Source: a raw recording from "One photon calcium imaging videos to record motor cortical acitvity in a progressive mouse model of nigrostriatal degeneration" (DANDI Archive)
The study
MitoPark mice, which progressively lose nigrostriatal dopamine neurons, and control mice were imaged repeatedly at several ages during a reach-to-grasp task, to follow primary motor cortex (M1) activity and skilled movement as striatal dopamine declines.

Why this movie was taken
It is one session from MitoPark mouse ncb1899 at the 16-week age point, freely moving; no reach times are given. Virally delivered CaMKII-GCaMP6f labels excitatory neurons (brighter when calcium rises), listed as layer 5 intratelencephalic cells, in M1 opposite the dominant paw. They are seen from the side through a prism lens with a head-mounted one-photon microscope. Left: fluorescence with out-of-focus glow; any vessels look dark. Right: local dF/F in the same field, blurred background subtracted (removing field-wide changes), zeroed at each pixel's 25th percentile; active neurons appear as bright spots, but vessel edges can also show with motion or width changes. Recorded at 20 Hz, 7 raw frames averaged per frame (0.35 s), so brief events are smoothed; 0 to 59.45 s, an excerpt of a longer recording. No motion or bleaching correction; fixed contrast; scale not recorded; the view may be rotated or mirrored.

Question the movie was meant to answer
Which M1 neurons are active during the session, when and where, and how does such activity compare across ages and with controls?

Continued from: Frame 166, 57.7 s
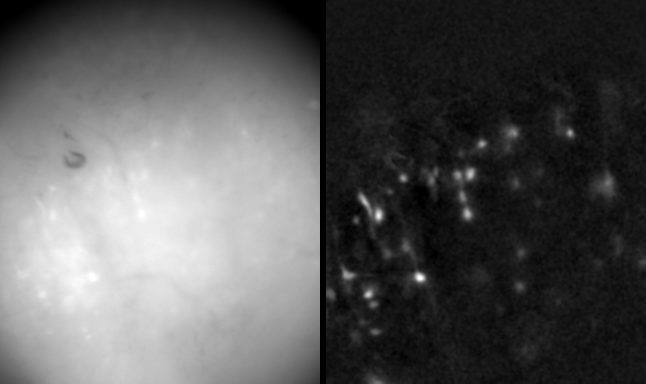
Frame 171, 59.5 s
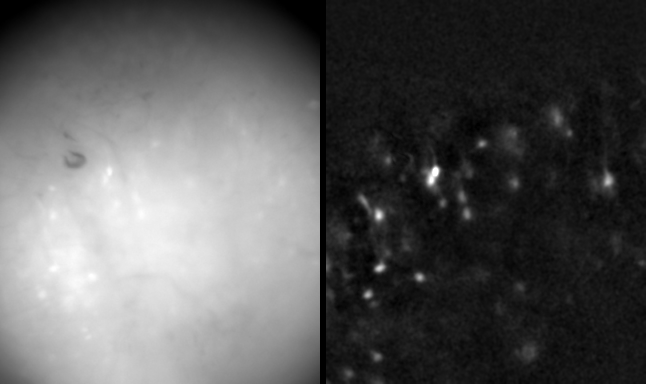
Firing concentrates in two adjoining excitatory neurons between the curved structure and mid-field as the broad recruitment subsides. The upper soma brightens from 58.1 s and the lower follows by 59.1 s. Both are intense at 59.5 s, also in raw fluorescence, which suggests strong bursts linked by shared input or local excitation. A thin process rises from the upper soma, and a small cell below them joins late.

The side-by-side mid-field cells fade almost completely and the column beneath them dims. The patch-edge neuron and its process decline together, so its burst was probably brief. A nearby patch cell becomes bright by 59.1 s, but the oblique process dims as it rises, so their timing does not support that process being its dendrite. On the far side, haze sharpens into a soma with a rising process, probably its apical dendrite, though focus may contribute.

Vessel edges strengthen around 58.1 to 58.8 s, then weaken while the intense pair persists, favouring calcium. The excerpt ends with sparse, shifting activity whose relation to movement or dopamine loss cannot be judged from this recording alone.

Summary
GCaMP6f reports calcium entering excitatory M1 neurons as they spike. Throughout the excerpt, a sparse set of neurons was active and its membership kept changing. A deep cluster in the strongly labelled patch led at 0 s, a mid-field pair followed by 1.7 s, and a broader set was recruited by 13.6 s. One patch neuron stayed very bright from 16.4 to 19.6 s, then firing built in cells below the curved structure, which peaked jointly at 26.9 to 27.6 s. A cell there stayed near peak from 36.4 to about 42 s, and a patch neuron from 40.6 to 47.2 s, so both probably spiked repeatedly. Some neurons were recruited again, including that cell below the curved structure at about 3.5, 8.4, 36 and 50 s. Recruitment broadened at 57.7 s, then concentrated in two adjoining somata by 59.5 s. Staggered, overlapping rises suggest partly shared input. Background subtraction hides field-wide rises; raw fluorescence rose by about 3% everywhere to 18.9 s, from an unknown cause. Intermittent vessel edges suggest the brain moved. No dopamine or behaviour was measured.

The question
The movie answers this partly. It shows where and when candidate neurons were active: in the patch, below the curved structure, in mid-field and on the far side. The clearest evidence is at 26.2, 46.2 and 59.5 s, when compact somata are bright, the strongest also in raw fluorescence, while vessel edges are weak. At 0 and 13.6 s, edges make nearby signals less certain. Overlapping cells, 0.35 s averaging and uncorrected motion prevent firm cell counts or spike timing. Without reach times, activity cannot be linked to grasping. One session from one mouse cannot show differences across ages or from controls, nor any effect of dopamine loss.

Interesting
1. Some neurons held high calcium for several seconds (36.4 to 42 s, 40.6 to 47.2 s). This could reflect persistent drive, posture or abnormal excitability, but two 16-week control recordings in the dataset also show somata bright for 8 s or more, so it need not be abnormal. I am fairly sure of the long elevations, but the brightest somata saturate the display, hiding smaller fluctuations. Motion-corrected traces aligned to video, electrophysiology and more age-matched controls would test the cause.

2. Close neighbours below the curved structure repeatedly fired in turn or together (20 to 27.6 s, 42 to 46.2 s, 59.5 s), possibly through shared input, local excitation or inhibition. I am moderately sure of the pattern, since overlap could mimic it. Cell-by-cell source extraction and shuffled pairwise correlations, then two-photon stimulation of single cells, would test it.

3. Active somata span much of the field's apparent depth, several with thin processes rising in the same direction (26.2, 59.5 s). These are probably apical dendrites, and some somata may lie outside layer 5. I am moderately sure of the dendrites and unsure of the layers. Scale calibration, histology and two-photon imaging of soma and dendrite would test both.

